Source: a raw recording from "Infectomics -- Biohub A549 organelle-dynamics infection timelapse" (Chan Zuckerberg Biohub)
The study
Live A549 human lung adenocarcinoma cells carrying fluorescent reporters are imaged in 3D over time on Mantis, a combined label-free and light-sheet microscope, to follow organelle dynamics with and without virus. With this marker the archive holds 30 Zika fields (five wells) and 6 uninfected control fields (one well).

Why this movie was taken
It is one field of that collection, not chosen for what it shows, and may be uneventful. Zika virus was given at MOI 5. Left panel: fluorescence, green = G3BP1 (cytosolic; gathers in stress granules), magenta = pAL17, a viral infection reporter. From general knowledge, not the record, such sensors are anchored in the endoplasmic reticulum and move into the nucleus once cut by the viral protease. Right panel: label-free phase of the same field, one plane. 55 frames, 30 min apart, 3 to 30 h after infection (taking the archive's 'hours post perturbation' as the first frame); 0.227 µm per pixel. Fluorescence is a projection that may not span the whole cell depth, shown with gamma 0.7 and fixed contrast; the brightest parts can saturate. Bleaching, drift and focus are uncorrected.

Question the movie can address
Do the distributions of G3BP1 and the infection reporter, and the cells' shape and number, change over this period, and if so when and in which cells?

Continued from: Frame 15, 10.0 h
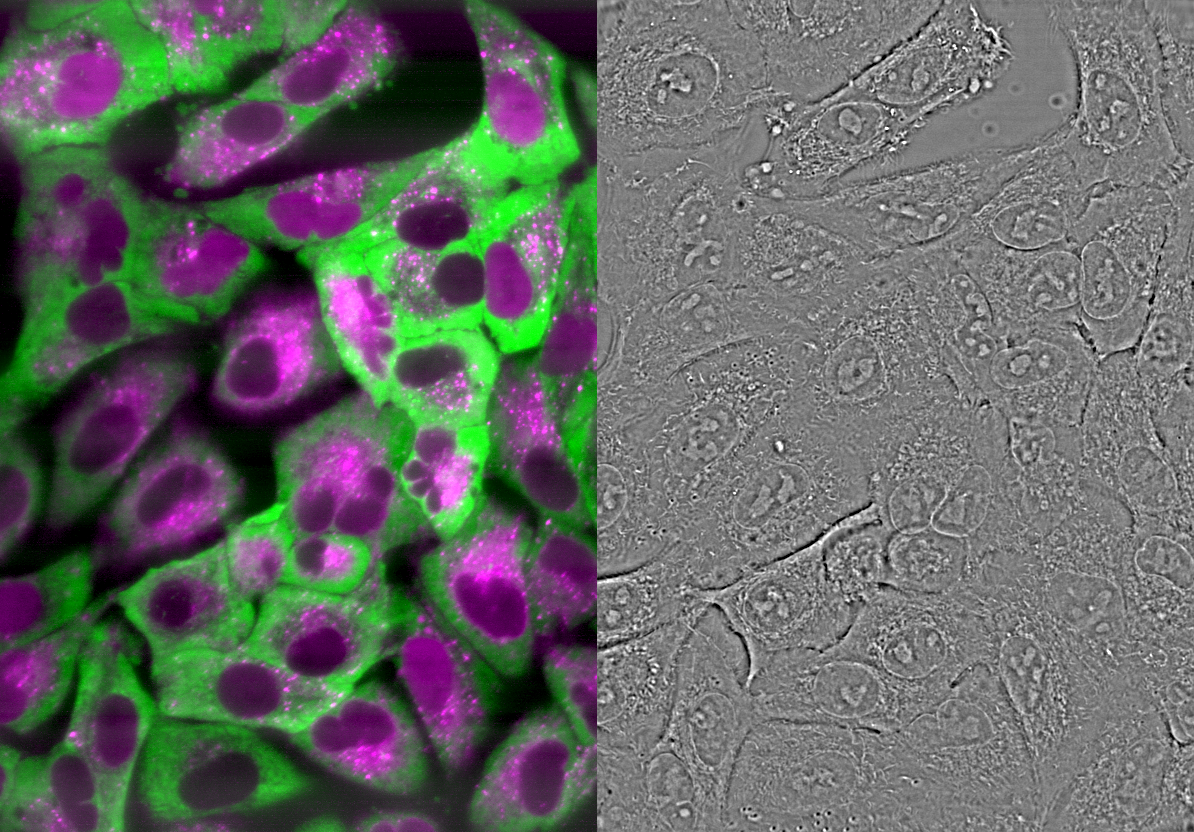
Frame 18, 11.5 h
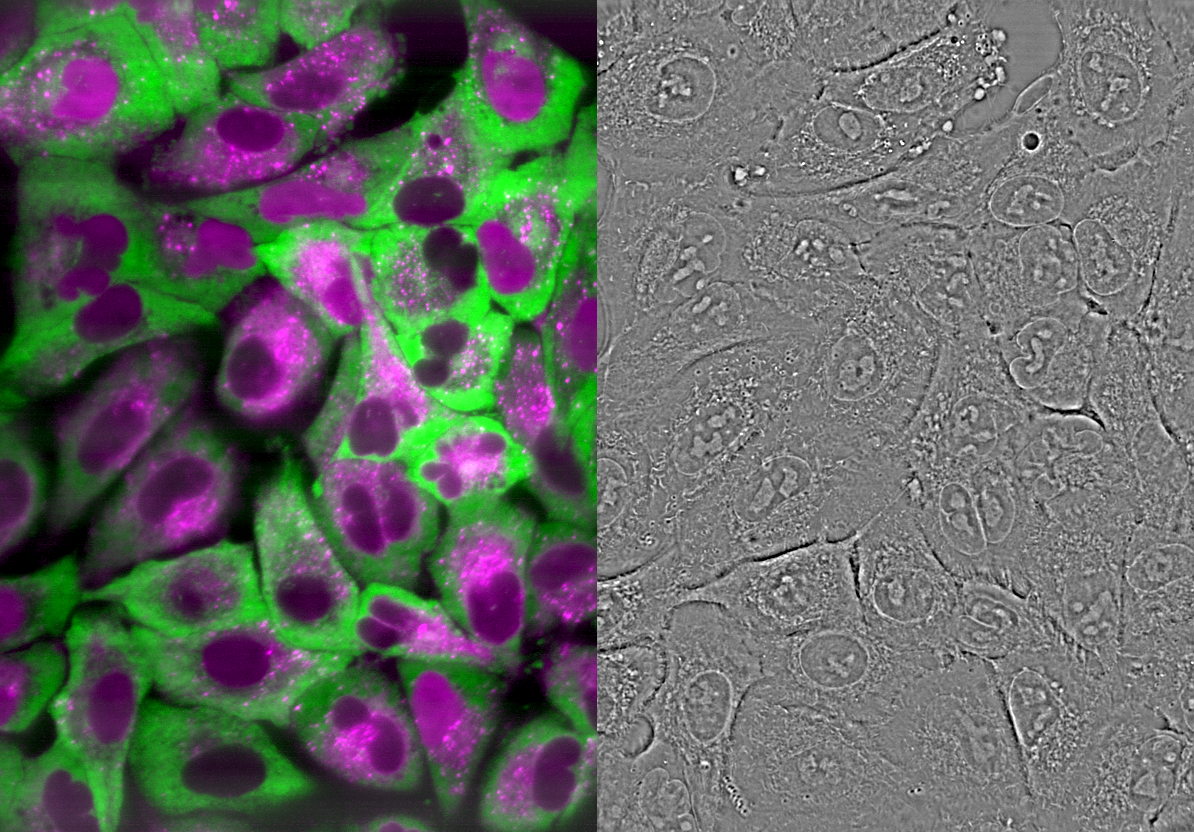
The two newest daughters are respreading and migrating apart while interphase nuclei around them change shape. The left daughter spread by 10.5 h, and by 11.5 h it probably lies above the binucleate cell, its pAL17-rich cytoplasm drawn into a long process between the strong G3BP1 expressers. Its sister moved the other way and keeps a lobed nucleus.

An earlier reading needs tempering: the scalloped nucleus has largely smoothed into a compact, notched one, so its lobes were partly reversible deformation, not proof of missegregation. A nearby strong expresser also went from an indented nucleus at 10.5 h to two apposed lobes by 11.0 h without rounding; phase suggests one folded envelope. Cytoskeletal forces on a soft nucleus, perhaps around the centrosome, probably contribute. The petal-like nucleus persists, and may still have a mitotic origin.

Nuclear pAL17 continues to climb in the upper cells, most in the upper-left one, so protease activity is probably sustained there. G3BP1 forms no convincing granules. In the pAL17-positive cell below the gap-side one, however, it gathers in a faint ring-shaped body against the nucleus. This may be cytoplasm within a young viral replication compartment: in other work Zika concentrates ER into large perinuclear compartments, mostly from about 16 h (PMC10754076), so identity is a guess.

The blebbed pair is flattening as neighbours close the gap below it, so it is recovering.

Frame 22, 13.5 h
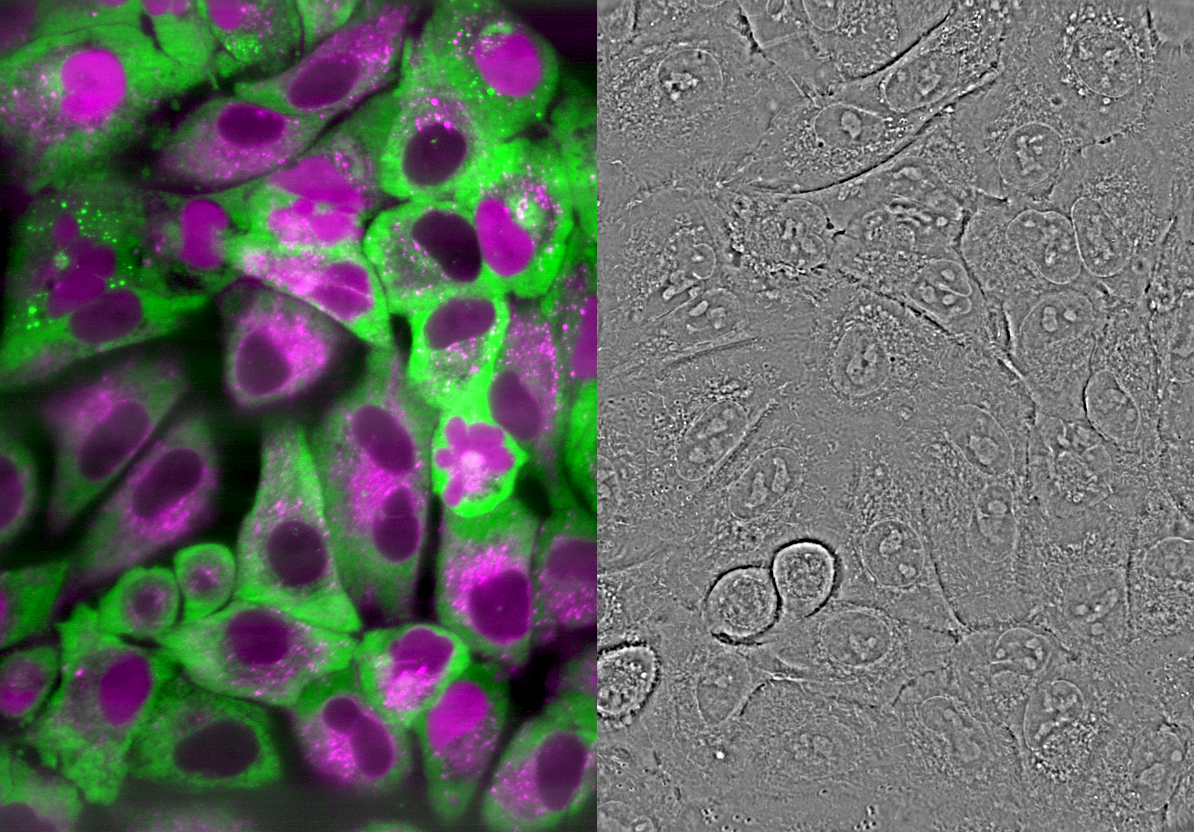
G3BP1 has begun condensing into probable stress granules in two separated cells, the first convincing ones here. At 12.0 h it was still smooth in both. By 12.5 h discrete puncta lacking matching pAL17 lie in the lobed-nucleus cell at the left and the cell beside the former gap, and they persist through 13.5 h, when a cell at the upper edge also shows a few. Viral double-stranded RNA activating PKR and stalling initiation would probably explain this, though other stresses remain possible. In fixed Huh7 cells only about 10% of Zika-infected cells held TIA-1 granules at 24 h (PMC6613768), so a minority response is expected. Both of the first cells stay flat, with intact nuclei.

The nuclei of both cells exceeded their cytoplasm in pAL17 hours before the puncta formed, so cleavage seems to come first. It is not sufficient: the upper-left cell has the brightest nucleus and smooth G3BP1. The petal-like nucleus also brightens by 13.5 h, suggesting spreading protease activity. The ring-shaped G3BP1 body beside one pAL17-rich nucleus has become brighter and more distinct.

Division continues: a spread cell contracts at 12.5 h, rounds at 13.0 h and becomes two daughters at 13.5 h. The apposed nuclei separate within one elongating cell, supporting binucleation, while the folded nucleus above the petal-like one smooths to an oval.

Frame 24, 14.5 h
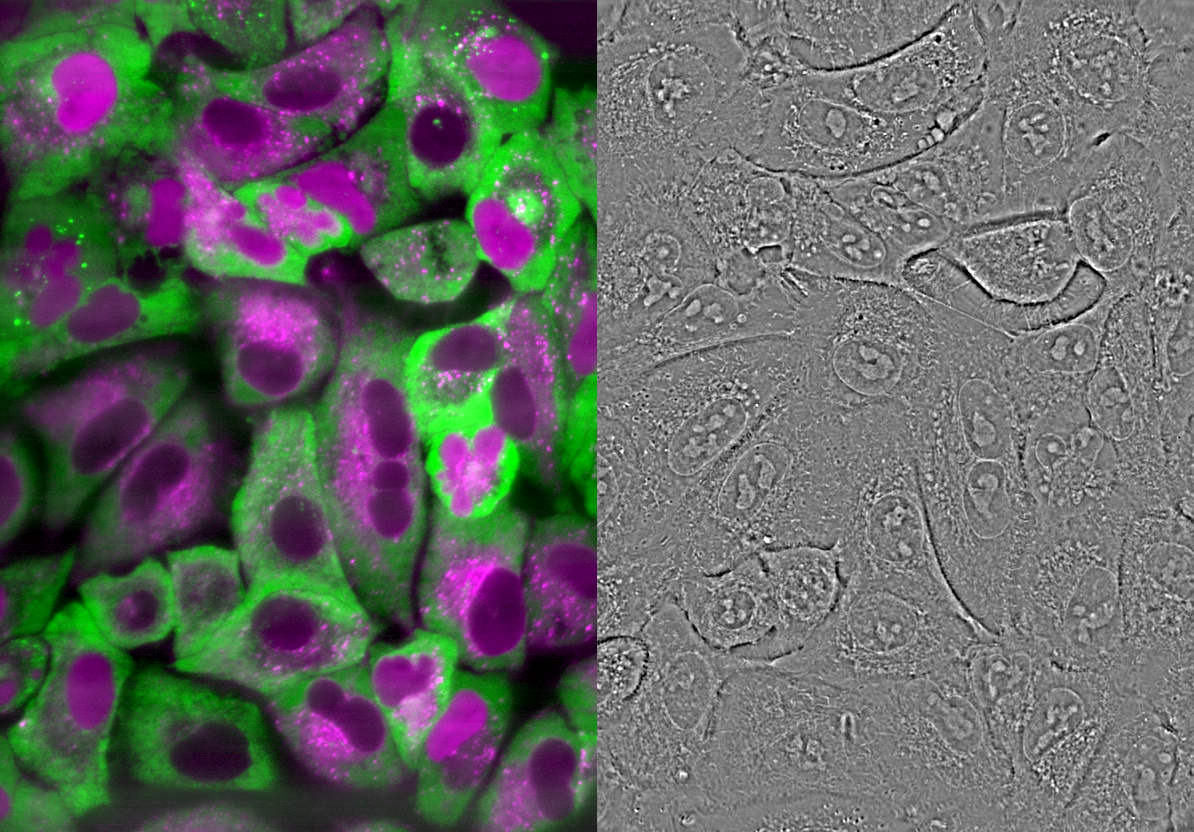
Stress granules persist while other cells still divide, so the population is splitting in its response to Zika. In the cell beside the former gap, whose nucleus is rich in pAL17, the G3BP1 puncta that formed at 12.5 h remain and now lie mostly around the nucleus; the cell at the upper edge keeps its puncta too. This fits protease activity accompanying translational stress, but the equally pAL17-rich upper-left nucleus still sits in a cell with smooth G3BP1, so the two are not tightly coupled. The first lobed-nucleus cell now shows fewer granules, suggesting partial disassembly rather than steady accumulation.

A strong G3BP1 expresser with little nuclear pAL17 kept an intact nucleus at 14.0 h, then contracted by 14.5 h. Its pAL17 puncta are scattered around a dark, bar-like patch, probably aligned chromosomes, so I read this as mitosis; division would confirm it.

The newest daughters have respread, and the blebbed cell at the edge is flattening. The petal-like nucleus retains its pAL17 but reshapes into broader lobes.

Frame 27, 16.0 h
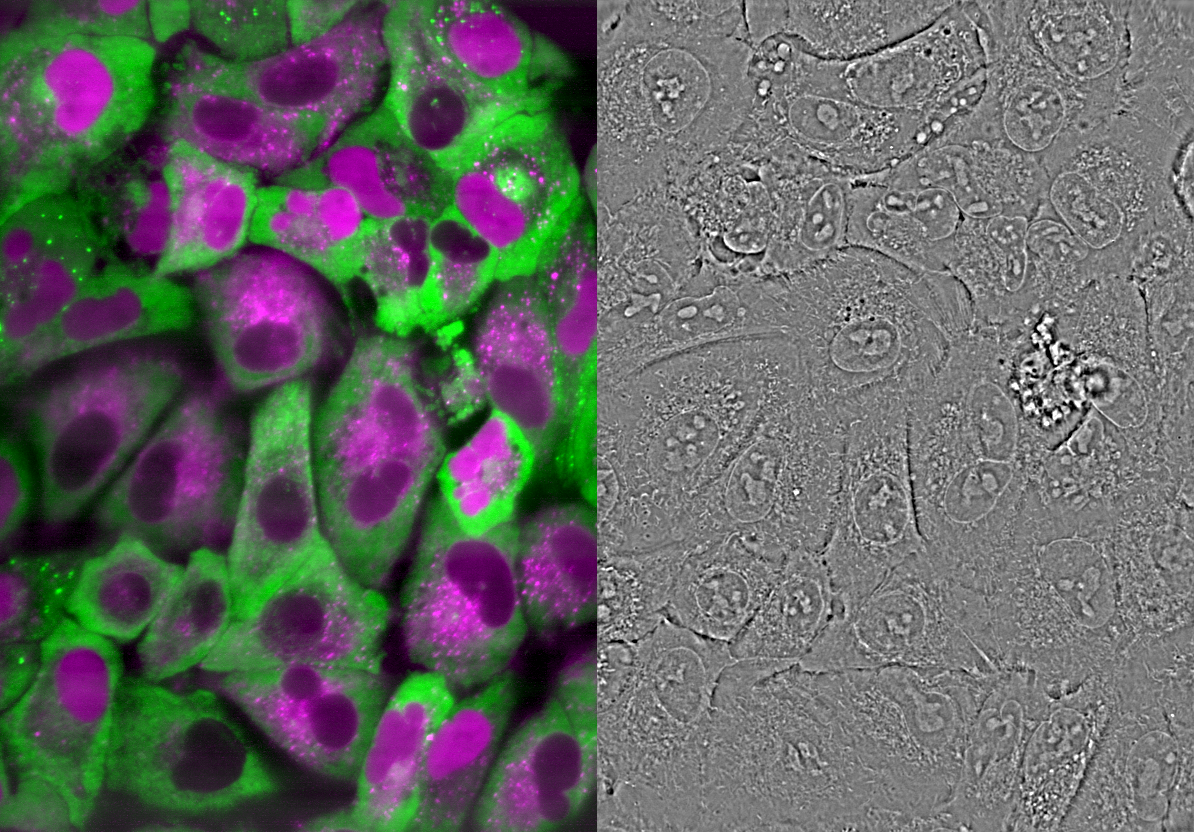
The first clear cell death has occurred: the strong G3BP1 expresser above the petal-nucleus cell was still attached with an intact nucleus at 15.5 h, but by 16.0 h it is a phase-bright cluster of blebs holding broken-up G3BP1. Collapse within 30 minutes into G3BP1-retaining fragments suggests apoptosis rather than simple lysis. Small G3BP1-rich puncta gathered beside its nucleus at 15.0–15.5 h, so stress probably preceded death. Its nuclear pAL17 stayed low, however, while neighbours with strong nuclear signal survive, including the petal-nucleus cell. Nuclear reporter level therefore does not predict death here, and Zika may not be the cause.

The bar-like patch was a metaphase plate: two daughters stood apart at 15.0 h and have respread with lobed nuclei low in pAL17. Granules persist in the earlier cells and now appear in one at the left edge. In the binucleate cell the small middle body seems to merge with the lower nucleus, so it was probably a lobe.

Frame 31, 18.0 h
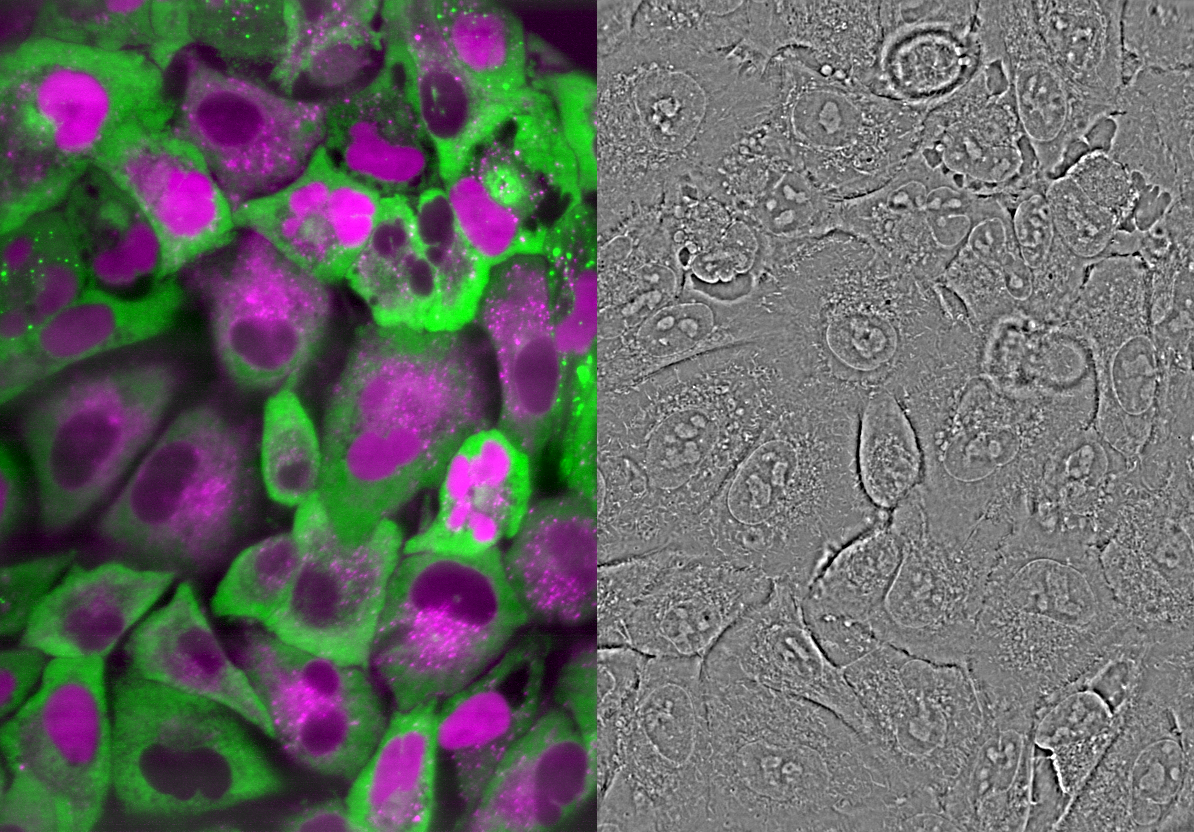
Zika's effects are becoming clearer while division continues. Several cells with strong nuclear pAL17 are losing adhesion: by 18.0 h two in the upper sheet have retracted, with rough or blebbing margins and clear spaces or swollen blebs around them, and one low in the sheet has pulled away from its neighbours. Viral damage is likely, so the earlier lack of any link between nuclear reporter and injury is weakening, though none of these cells has disintegrated.

In the binucleate cell nuclear pAL17 rises steadily, clearest in the lower nucleus, while G3BP1 stays smooth, suggesting protease activity without stress granules.

The elongated central cell kept its nucleus at 17.0 h, held a metaphase plate flanked by pAL17 puncta at 17.5 h, and made two daughters by 18.0 h. A top cell also rounded at 17.5 h but has not divided; mitosis or death remains open.

The dead cell's G3BP1 largely disappeared by 17.0 h although its rounded remnant persists, probably through membrane leakage, or because it lifted out of the imaged depth.

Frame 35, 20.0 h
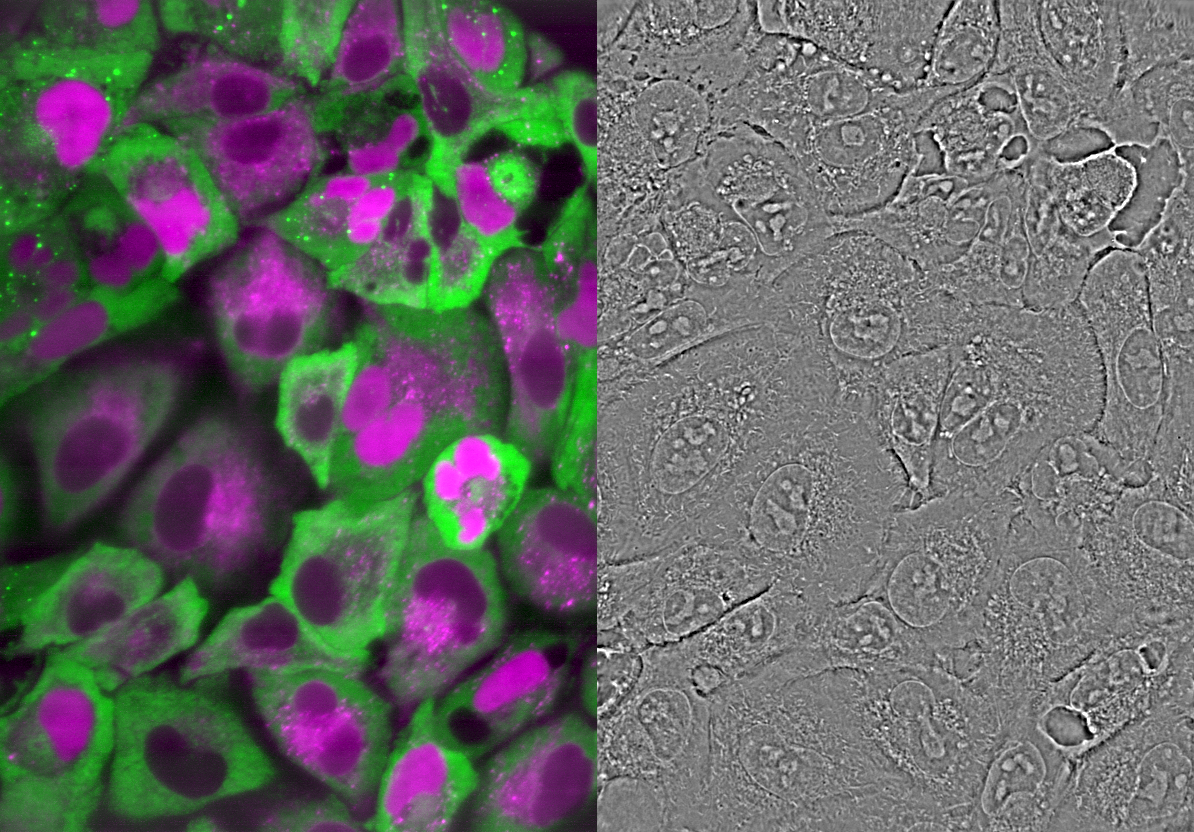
Zika-associated injury is deepening in some cells, while others finish dividing normally. In three cells with strong nuclear pAL17, two in the upper sheet and one low down, large compartments lacking both markers enlarge or round up. These could be fluid-filled vacuoles, dilute blebs or gaps between retracting cells. In other Zika studies, ER-derived vacuolisation precedes death, but one plane cannot establish that here. One upper nucleus also bends and narrows. The cell to their left has flattened and lost its swollen bleb, so such injury can reverse.

The top cell had rounded for mitosis: it became two daughters by 18.5 h, now respread with nuclei low in pAL17. The central daughters also respread, and their thin link gives way by about 19.5 h, possibly completing abscission.

Both nuclei of the binucleate cell now carry pAL17, with smooth G3BP1, strengthening the case for protease activity without stress granules. Two other pAL17-rich cells cross that threshold at 20.0 h: the upper-left cell and the upper cell with the lobed nucleus both show probable granules where G3BP1 was nearly smooth at 19.5 h, and the upper-left cell's diffuse G3BP1 dims, as expected if the protein moves into condensates. The upper-left nucleus had been filling with pAL17 since about 8 h, so here granules lagged cleavage by roughly half a day. The petal-like nucleus consolidates into fewer, broader lobes.

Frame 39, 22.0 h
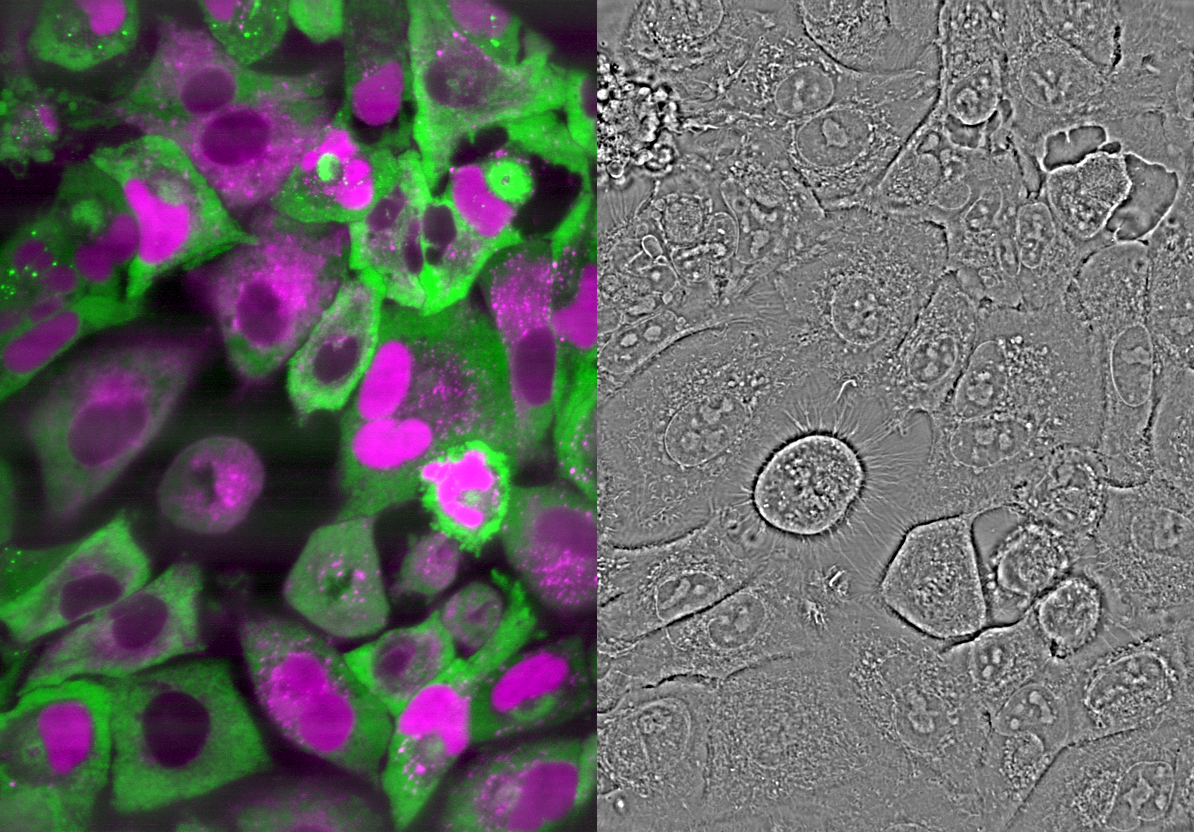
The first death matching the expected Zika sequence has occurred. The upper-left cell, with strong nuclear pAL17, granules and dimming diffuse G3BP1, remained attached through 21.5 h, then collapsed by 22.0 h into clustered blebs with little reporter left, about two hours after its granules formed. Viral damage is its likeliest cause.

The petal-nucleus cell now has a ragged, blebbing margin and crowded lobes. The granule-bearing upper cell with the lobed nucleus rounds up by 21.0 h, then partly relaxes by 22.0 h around a bright G3BP1 body beside its nucleus, resembling the ring-shaped one in the vacuolated cell nearby. Both may mark viral replication compartments: in other work Zika gathers ER beside the nucleus (PMC10754076) and G3BP1 is found in its replication complexes (PMC6613768). Nothing here labels them.

The low cell's marker-free compartments vanish by 21.0 h as it respreads, favouring reversible blebs or gaps over vacuoles there.

Cells with low nuclear pAL17 keep cycling: one rounds at 21.5 h and makes two daughters by 22.0 h. A large flat cell rounds on retraction fibres, and a neighbour contracts around a probable chromosome patch; both are probably mitotic.

